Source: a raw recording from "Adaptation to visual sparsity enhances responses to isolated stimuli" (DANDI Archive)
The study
The authors image genetically targeted neurons of the motion-vision pathways in the optic lobe of living, head-fixed flies viewing light and dark patterns. They ask whether and how these neurons adapt to stimulus sparsity, that is, whether contrast changes are rare and isolated or dense. The optic lobe is built of repeating columns serving neighbouring points of the visual field, with ON (brightening) and OFF (darkening) pathways.

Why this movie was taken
It is one of many recordings across cell types, not chosen for what it shows. It shows Mi1 neurons (ON-pathway medulla cells) expressing GCaMP6f (brighter = more calcium; +;UASGC6f;R19F01) in a female, 2-7 days old, in one optical plane. Top: fluorescence, background-subtracted. Bottom: change from each pixel's clip median (grey none, white brighter, black dimmer). The clip covers about one minute, from 4.8 min into a 13 min recording; four raw frames are averaged per frame, about 0.31 s apart at the stated 13 frames/s (the file also carries a conflicting rate of 3). Stimulus identity and times, and scale, are not recorded. Speckle is photon noise; paired black and white edges may be tissue motion, faint stripes stray stimulus light. Large alignment jumps were undone in 5 raw frames; bleaching was not corrected.

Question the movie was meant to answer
Does Mi1 calcium change during visual stimulation, and if so when, where, and together or separately across the field?

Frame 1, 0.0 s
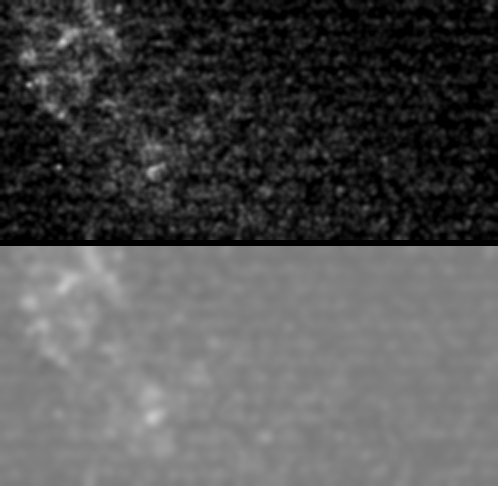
Mi1 neurons carry brightening signals through the fly's ON motion pathway. From other work, each medulla column holds one Mi1, with its cell body in the outer rind and a neurite that branches in layers M1, M5 and M9-10. L1 drives it mainly through inhibitory glutamate: light hyperpolarises the photoreceptor's target L1, glutamate release falls, and Mi1 depolarises; GABA receptors also shape this ON response (PMC6845231). Calcium then enters and promotes acetylcholine release onto T4, the first direction-selective ON cells (PMC5435463). GCaMP6f reports that calcium, lagging the voltage. Because columns map visual space, a uniform flash should engage neighbouring Mi1s together and a moving edge one after another. The study asks whether such responses adapt when contrast changes are rare rather than dense.

Two groups of Mi1 processes are already active: a cluster of thin, beaded neurites at nearly three times its resting level, and, beside it, a patch around a compact swelling at three to four times rest. The most distant processes stay close to rest, so calcium is raised in part of the plane only. The same beads and swelling are resolved dimly in the clip median, so these arbors lie in the plane and raised calcium is the likeliest reading. The swelling is probably a bouton or arbor branch, though no synaptic marker shows it.

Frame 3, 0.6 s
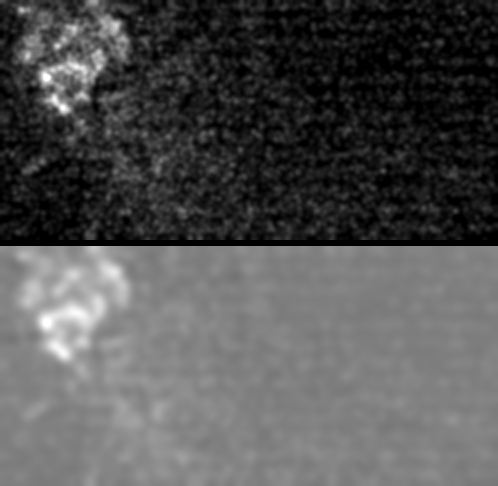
Calcium is rising in one cluster of Mi1 processes while it falls in part of the neighbouring group. The cluster brightens at each step and most steeply in the last 0.3 s, when its inner beads, including a near-closed loop, reach about six times rest and its outer beads about four. Over the same time the separate swelling drops from 4.6 to about 3 times rest, while another process between the two still brightens. These Mi1s are therefore not answering one uniform flash. Columns viewing different points were probably brightened at different times, with L1's inhibition lifting in one group as the other group's calcium is pumped out and buffered.

The net's outline changes too, because the tissue slides sideways by about half a bead's width in each step. The loop itself is part of the fixed arbor, since it also appears in the clip median. Sideways motion moves such an arbor without making it several times brighter, and bleaching would dim it, so calcium explains the rise best. The ring is built of separate beads joined by neurites, which suits an arbor better than a rim of cytoplasm around a nucleus.

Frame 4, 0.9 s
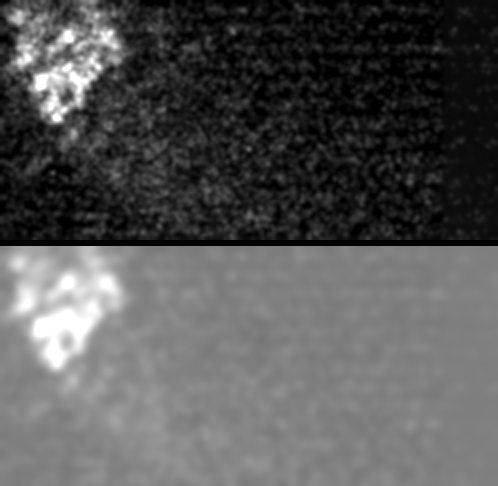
The Mi1 processes in this cluster keep gaining calcium, and the outer beads now catch up with the inner ones. The inner loop, tip and inner edge passed half of their high level by about 0.5 s, and most outer beads follow about 0.3 s later, now at six to seven times rest against eight for the inner group. A bright edge reaching these columns in turn could give that order, although one central bead was early and a difference of one frame is too little to establish a travelling front. Shared depolarisation, as L1's glutamate release falls over several columns, remains the simplest account of the rise.

The empty strip along one margin shows that a displacement was corrected here, by about a bead's width. Once that sideways shift is allowed for, the same beads are still brighter, so the step is not a product of the correction. The loop's gap narrows to a small hole between bright beads, which fits packed neurites.

The neighbouring tissue remains well above rest but continues to fall, so the two groups are changing in opposite directions and there is no response of the whole field.

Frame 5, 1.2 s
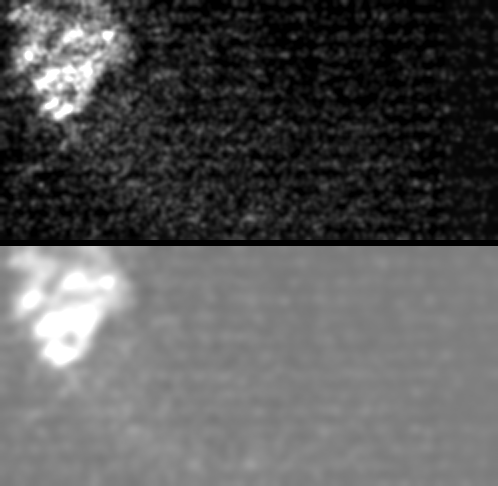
The Mi1 cluster nears its peak, with the inner beads already level at about eight times rest and the outer ones still gaining. Calcium entry is probably now close to balanced by pumping and buffering in the inner group, and the lag of GCaMP6f would smooth that approach. In other flies Mi1 calcium answers a 5 s flash with a peak that decays to a plateau within about 2 s (PMC6845231), so a sustained signal is within the cell's normal repertoire if the light stays on.

The filled loop, the elongated beads and the split tip do not show calcium moving between compartments. Four raw frames are averaged here while the brain is still settling sideways after the jump at 0.9 s, and this smears neighbouring beads together.

The neighbouring processes, including the earlier swelling, keep losing signal, from nearly three times rest to a little over twice. Their fall while the cluster holds its high level again points to separate drive, probably to different columns, rather than to light reaching the whole field at once.

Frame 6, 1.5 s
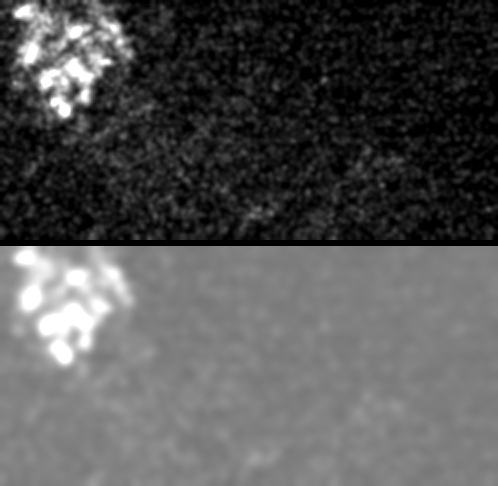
The whole Mi1 cluster now shares its high calcium: the inner and outer beads both stand at about eight to nine times rest. The outer-corner bead makes the largest gain, which completes the outer group's slightly later rise, while the inner group has changed little for about half a second. Calcium entry and clearance are probably near balance across these arbors.

The signal separates into compact beads with darker gaps, and the tip becomes a tight pair. These are probably varicosities or arbor branches, where transmitter release sites could lie, but no synaptic marker confirms that. Their sharpening comes from renewed stability after the displacement, since the dim margin left by alignment has also gone. The filled loop at 1.2 s was therefore motion blur rather than new calcium.

The neighbouring tissue is still nearly twice its resting level but has lost more than half of its initial excess. Its calcium is clearing while the cluster's is held, and a few distant processes are beginning to rise. The field therefore contains several groups on different time courses, not one response.

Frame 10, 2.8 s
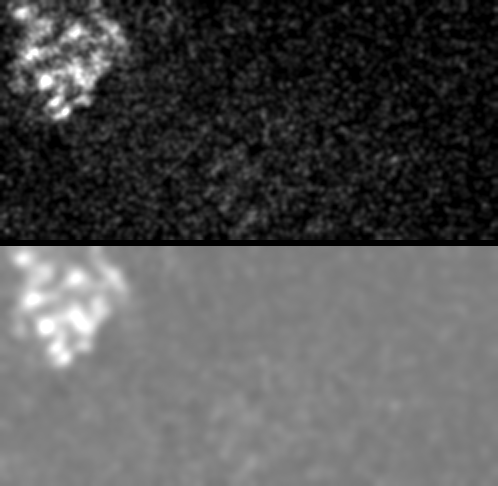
The Mi1 cluster is starting to lose calcium after holding near its peak until about 2.5 s. By 2.8 s both inner and outer beads have fallen by about 15% from their high level, as expected if pumps and buffers begin to win over a weakening input. The main beads and the loop keep their places, and small sideways slips explain the reshaped tip. All of the cluster remains at least seven times above rest, so recovery has barely begun.

At the same time, distant Mi1 processes have had a separate response. Tissue far from the cluster rises from about 1.5 s, peaks at 2.2-2.5 s with some local processes at three to four times rest, and is already subsiding at 2.8 s. A region without labelled arbors stays flat, so stray light does not account for it. The neighbouring group has meanwhile cleared most of its early calcium.

Three parts of the field thus peak at different moments over about two seconds. Brightening that reaches different columns in turn could do this, but the time and form of the stimulus are unknown. The cluster's decay cannot be called adaptation, because it could equally be the end of the light or Mi1's own transient response.

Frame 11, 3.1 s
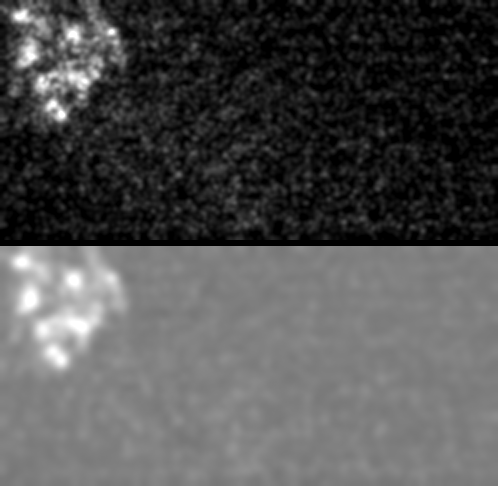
The two parts of the Mi1 cluster begin to separate: the inner loop and its neighbours lose a little more calcium, while the outer corner, streak and central bead hold theirs. The inner group falls from about seven to six times rest, whereas the outer group stays near seven and a half. The same pumps and buffers serve all these arbors, so a shared fall should lower them together. Continued input to the outer processes, or faster clearance in the inner ones, fits better. If the two groups belong to different columns, brightening may be outlasting in one what has ended in the other.

One noisy step cannot settle this, and a sideways slip of a few tenths of a bead's width also reshapes the fine branches beside the tip. That slip moves both groups alike, so it does not explain why their brightness diverges.

The distant processes that peaked at 2.2-2.5 s are now close to rest apart from one small area. Their rise and fall within about a second resembles a brief calcium entry cleared at the speed GCaMP6f allows, in contrast to the cluster's longer signal.

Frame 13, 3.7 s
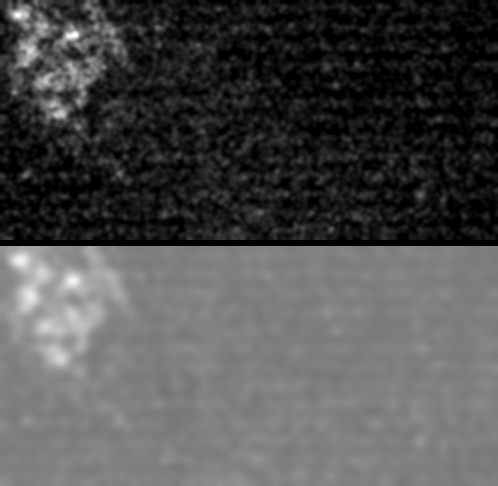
The Mi1 cluster probably clears calcium faster now, as the drive that held these arbors depolarised weakens. Between 3.1 and 3.4 s the loss is small and uneven, with the tip pair still bright. In the next 0.3 s the tip, the loop and the large beads dim together, while the cluster's outline and most bead positions stay put. That shared drop in place fits falling calcium better than the patchy change at 3.1 s did. The outer-corner bead and one central bead keep the most signal, and the cluster remains above its median.

Faint stripes also cross the whole field at 3.7 s, possibly stray light from a display change. If so, the stimulus may have switched near this step, but the decline began earlier, so the switch cannot have started it. Stray light could also alter the background subtraction, and the softened beads allow some motion, so part of the drop may not be calcium. Other columns show no clear response.

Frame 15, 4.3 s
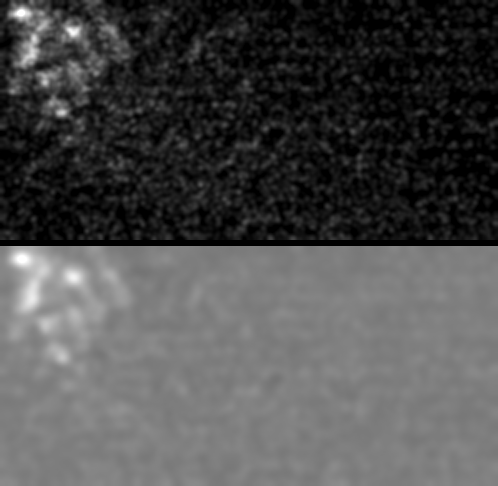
Calcium keeps falling in the inner Mi1 processes while the outer ones have stopped losing it. The loop, tip and inner edge drop from about 4.3 to 3.2 times rest over 0.6 s, whereas the corner, streak and central bead stay between six and seven times rest. The inner group has now halved its excess in little more than a second, close to what GCaMP6f and ordinary clearance allow once entry stops. The outer group must still be receiving calcium, or clearing it far more slowly.

Larger varicosities could clear slowly because they have less membrane, and so fewer pumps, per volume. However, some large inner beads fade with the fine branches, so bead size alone does not sort the two groups. The outer processes more likely belong to columns, or to a layer, still under excitatory drive.

The tissue is nearly steady sideways over these steps, and the inner beads weaken in place, so leaving the plane is not needed to explain their loss. The faint stripes last through 4.0 s and are gone at 4.3 s, yet the loop and tip do not recover, so stray light upsetting the background subtraction cannot explain it either. Most distant processes are back near rest.

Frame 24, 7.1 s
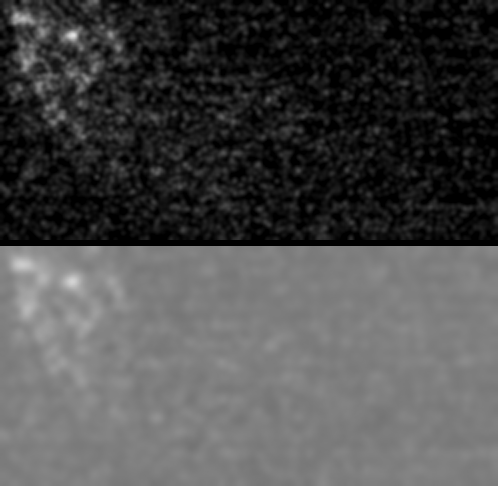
The Mi1 cluster dims in two phases, and its two parts remain distinct. From 4.3 to about 5.8 s the inner group stops falling, at about three times rest, and the outer group stays near six; both then decline, the outer group to between four and five times rest by 6.8-7.1 s and the inner to about two and a half. The outer-corner bead, its streak and the central bead thus fade with the rest for the first time, but from a higher level.

GCaMP6f usually decays within about a second, so several seconds of signal need continued calcium entry. A sustained or repeated brightening of these columns, or persistent depolarisation of the cells themselves, could supply it; the movie cannot choose. The slow clearance I suggested for large varicosities looks insufficient as the sole cause.

The corner and central beads shift slightly together, but this is a sideways slip of the whole arbor. The dim arbor in the clip median shows the same beads in the same arrangement, so low resting calcium, rather than absence from the plane, makes this cluster nearly dark for most of the clip. Faint stripes recur without a matching response, weakening them as a stimulus marker.

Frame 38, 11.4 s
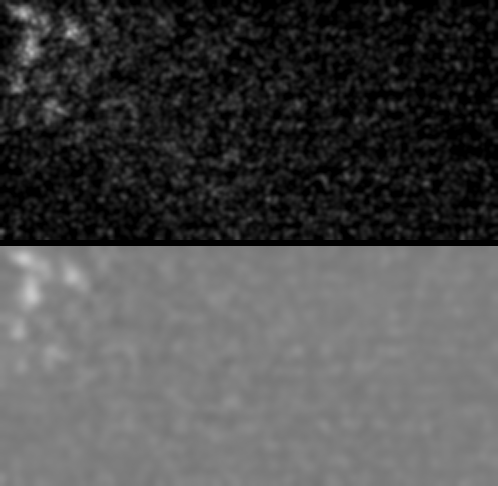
Calcium returns almost to rest in the inner Mi1 processes but stays high, and then rises again, in the outer ones. The inner loop, tip and edge briefly hold at 7.4 s, then fall to nearly their resting level at 8.6 s, and stay within about half of it above rest afterwards. The corner, streak and central bead dip at 8.6 s to little more than three times rest, then climb in uneven steps to about five times rest near 11.1 s before slipping back at 11.4 s. The outer group's loss was therefore a temporary dip, and renewed calcium entry is the likeliest cause of its recovery.

The inner net is not lost from focus. Averaged over these seconds it still shows its loop and beads at low brightness, in register with the rest of the arbor, so only its calcium has fallen. One part of the cluster can therefore be driven while the part beside it rests, as expected if they belong to different columns, or perhaps to different layers, with different input.

The dip at 8.6 s has no consistent relation to the stripes, and other processes stay near rest, so this was a local episode.

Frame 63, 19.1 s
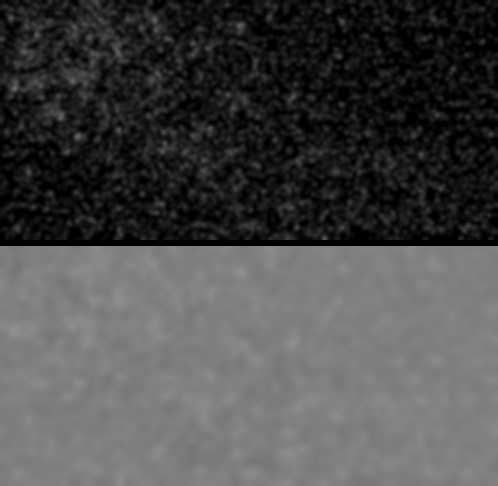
The last active Mi1 processes return to resting calcium: the outer corner, streak and central bead fall from about four times rest at 11.4 s to rest by 18.8-19.1 s. Their decline is interrupted. They sink to about two to three times rest by 15.4 s, rise together to about four at 15.7-16.0 s, then fade, with the corner and central beads leading and the lower beads still bright until about 17.8 s. All have lost their excess within the next second. Throughout, the inner net stays near rest.

The abrupt shared rebound at 15.7 s suits a further pulse of calcium entry into these arbors. Nearly 20 s of signal is too long for one entry reported by GCaMP6f, which clears within about a second, so repeated or sustained drive is more likely. The lower beads' late fading suggests that not every outer process receives the same input.

What remains is the resting arbor: averaged together, frames at this level show the same beads in the same places, too dim to stand out one frame at a time. The cells have not vanished or left the plane. Stripes accompany both the rebound and the next decline, and other tissue shows no clear response.

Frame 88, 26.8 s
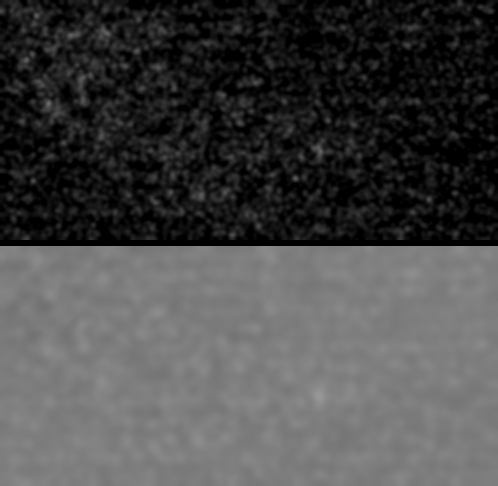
Mi1 processes in this plane spend these eight seconds mostly at resting calcium, with two brief, faint exceptions. At 23.7 s patches in distant processes reach about three times their low resting level in a single frame, and are gone by the next. At 26.2 s the inner part of the old cluster, including its loop, brightens by about two thirds for one frame while its outer beads stay at rest. Both are near the limit of the noise, but the second traces a known arbor, so a small calcium entry cleared within about 0.3 s is plausible. Isolated bright specks elsewhere are smaller than the beads and do not recur, so photon noise explains them.

Otherwise the glow over the cluster is the arbor itself at rest: averaging these frames recovers the same beads and loop, and the oblique neurites beside them. Out-of-focus tissue would not give that sharp pattern.

The quiet therefore means low calcium in these processes, not their absence. Faint stripes come and go without a rise following consistently. If they mark display changes, these columns were barely driven. Silence alone is not evidence of adaptation.

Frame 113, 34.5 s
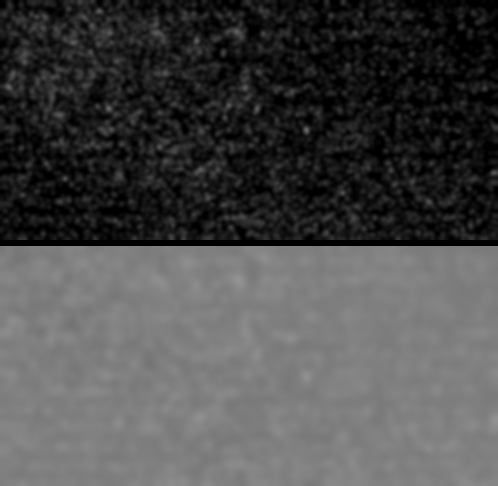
A brief calcium rise passes through Mi1 tissue next to and beyond the old cluster, the clearest change outside it since the opening seconds. It begins at 30.5 s, peaks at 30.8 s when both the neighbouring and the distant processes roughly double, and is back near rest by 31.4 s. A weaker rise follows at 32.0 s and another, in distant processes only, at 33.5 s. Each lasts about half a second, which suits short entries of calcium cleared and reported by GCaMP6f.

The old cluster stays at rest through all three, so this is again a local response. It covers many processes at once on the first occasion, as if a bright feature reached several columns together, and fewer afterwards. Whether the later rises answer weaker stimuli or the same columns respond less cannot be told without stimulus times, so this decline is not evidence of adaptation.

Tissue without labelled arbors stays flat, and the swelling that was bright at the start brightens again in place at 30.8 s to nearly three times rest. Both argue against stray light and against arbors drifting into focus. Stripes accompany the start at 30.5 s but are weak at the peak.

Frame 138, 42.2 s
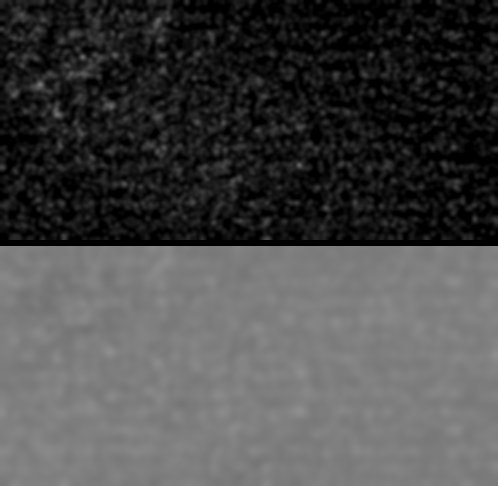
The Mi1 arbors in this plane again give no detectable calcium response, and the field stays near its clip median for another eight seconds. The persistent glow grows slightly grainier at 36.9 s and 42.2 s, where a few brighter specks line up within it, but it is smoother in between. Photon noise on resting GCaMP6f makes any one frame grainy; averaging the interval recovers the same beads, loop and oblique neurites as before, so some of the aligned specks are probably real varicosities at rest. The arbors are therefore in the plane and quiet.

The short rises of 30.5-33.5 s do not recur, so they were not part of a regular series continuing at the same pace; a rare or local stimulus remains possible. Stripes are strong in several frames, including 40.0 s, without beads or neurites lighting up, which weakens them further as a sign of effective drive. Either these columns receive no brightening, or they do not respond to it, and neither silence nor its length demonstrates adaptation.

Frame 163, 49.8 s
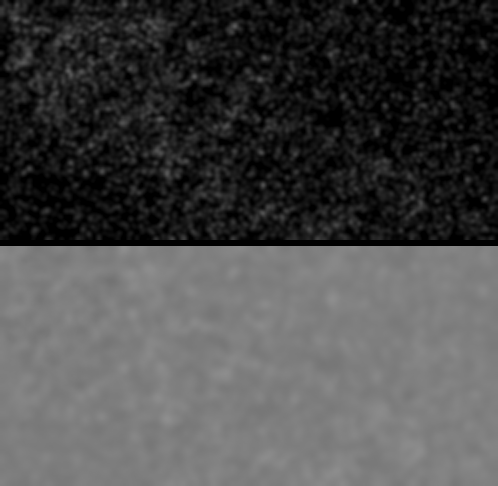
Mi1 processes respond briefly and in separate places during this interval. At 46.2 s the inner beads of the old cluster rise by about 85% while its outer beads stay at rest, and distant processes roughly double at the same time; both are nearly gone by 46.8-47.4 s. At 48.9 s a different, oblique neurite and the processes around it, far from the cluster, reach about four times rest, still stand high at 49.2 s, and are back near rest by 49.5 s. That distant rise is the largest change here.

Short calcium entries, cleared within about half a second and reported by GCaMP6f, fit both episodes. The inner cluster shows only a weak rise at 48.3-49.2 s, so the strongest responses move from place to place, as local brightening of different columns would produce. The curved row of beads seen at 46.2 s is part of the fixed arbor, and some of the specks at 42.2 s probably were as well.

Tissue without arbors stays flat, and the stripes are strong at 48.6 s, just before the distant rise, but also in frames with no response. By 49.8 s the field has returned to rest.

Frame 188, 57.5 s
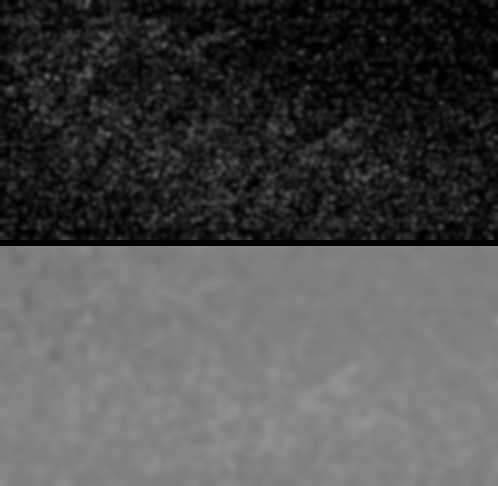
Mi1 processes far from the old cluster enter a longer active phase after about four seconds near rest. From 54.5 s the distant tissue rises, with ups and downs, to between 20 and 85% above rest until 57.5 s; one oblique neurite reaches three to five times rest, most strongly at 56.3 s. It lies where an oblique process lit up at 48.9 s, so the same arbor is probably responding again. Neighbouring tissue gains up to about 50%. The repeated peaks suggest a series of calcium entries, or a changing input, rather than one event decaying for three seconds, since GCaMP6f would clear one entry in about a second.

The old cluster stays at rest throughout. Parts of it lie slightly below their clip median only because that median includes the bright opening seconds; this is not a tilt. The active processes brighten where the resting arbor already shows them, and tissue without arbors does not follow, so calcium is the likeliest cause.

The response again favours some columns over others. Clear stripes at 52.3 s bring no immediate rise. Without stimulus times, neither the visual drive nor adaptation can be judged.

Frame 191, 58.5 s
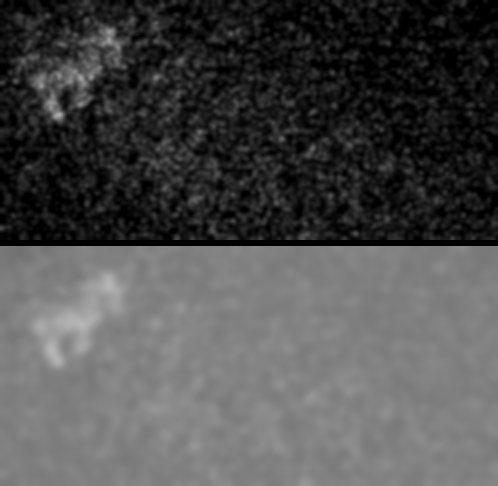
The inner Mi1 processes of the old cluster light up strongly for the first time since the opening seconds, because calcium is entering several neighbouring arbors. They are at rest at 57.8 s, nearly double at 58.2 s and about three and a half times rest at 58.5 s, in every inner bead together: the loop, the tip and the inner edge. A rise over about 0.6 s suits a shared depolarisation reported by GCaMP6f.

The outer corner, streak and central bead do not join in and stay at rest, although they outlasted the inner group early in the clip. The two groups can therefore be driven independently. A depth change would not raise the inner beads several-fold while leaving their in-focus neighbours unchanged, and the tissue moves little sideways. The new prong and the dark gap are parts of the arbor already present in the clip median.

This return shows that the early loss was reversible, not bleaching. Other tissue also responds: neighbouring processes reach nearly twice rest at 58.5 s and distant ones, already active, rise by about two thirds. The response is thus broad but uneven, and its unknown stimulus prevents a claim about adaptation.

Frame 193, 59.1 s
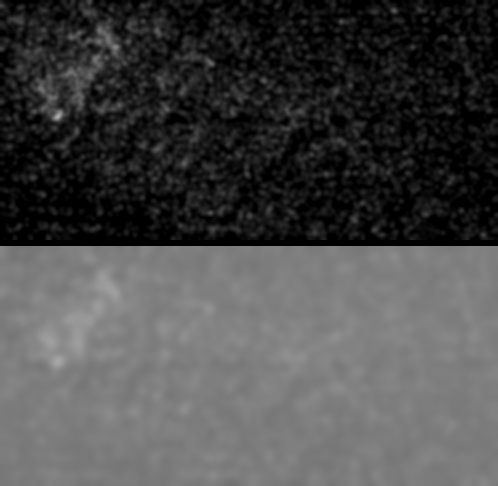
The inner Mi1 processes lose part of their calcium almost at once, as expected if a short entry has ended and pumps and buffers are clearing it. They fall from about three and a half times rest at 58.5 s to two and a half at 58.8 s, and then stay there at 59.1 s, so clearance is incomplete and some input probably continues. The outer beads of the cluster remain at rest.

The neighbouring and distant processes run a slightly different course. They are still near their peak at 58.8 s, at almost twice rest, and have dropped to rest by 59.1 s. Such a fall over 0.3 s is fast for GCaMP6f, so these small signals may include noise, but tissue without arbors shows no matching change. The inner cluster peaks one frame earlier and holds its signal after the others have lost theirs, which points to separate inputs.

The prong that seems to vanish and return, and the tip that stands out as the brightest point, are at the scale of single-frame noise on dim beads; the tissue moves very little here. Local calcium differences along the arbor cannot be claimed from them.

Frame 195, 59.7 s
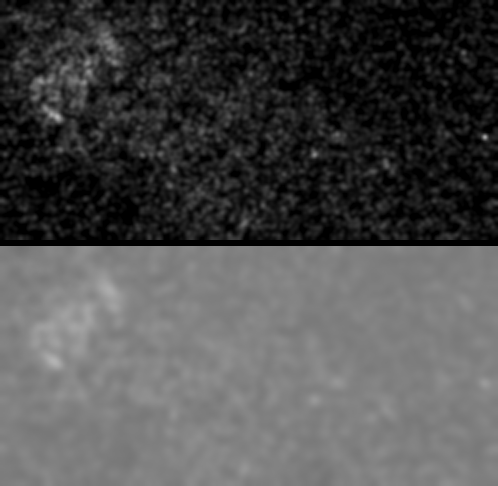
The inner Mi1 arbors stop losing calcium and gain again, from a little over twice rest at 59.4 s to nearly three times rest at 59.7 s. Neighbouring and distant processes, which were near rest at 59.1 s, rise with them by about 60%. A renewed calcium entry, shared by several groups this time, would hold GCaMP6f up in this way. The outer corner, streak and central bead stay at rest, so even this broader rise leaves some processes out.

Two rises about 1.2 s apart suggest repeated drive, perhaps successive brightening of the same columns, but two are too few to show a rhythm and the stimulus is unknown. The ring of beads and the oblique tip belong to the resting arbor, and at this low brightness noise alters their outline from frame to frame; the tissue shifts only slightly sideways. Drift through the plane is not needed, since the inner beads rise while their neighbours in the same focus do not.

A few isolated specks in distant tissue appear only at 59.7 s and could be photon noise or small boutons. Nothing here tests adaptation.

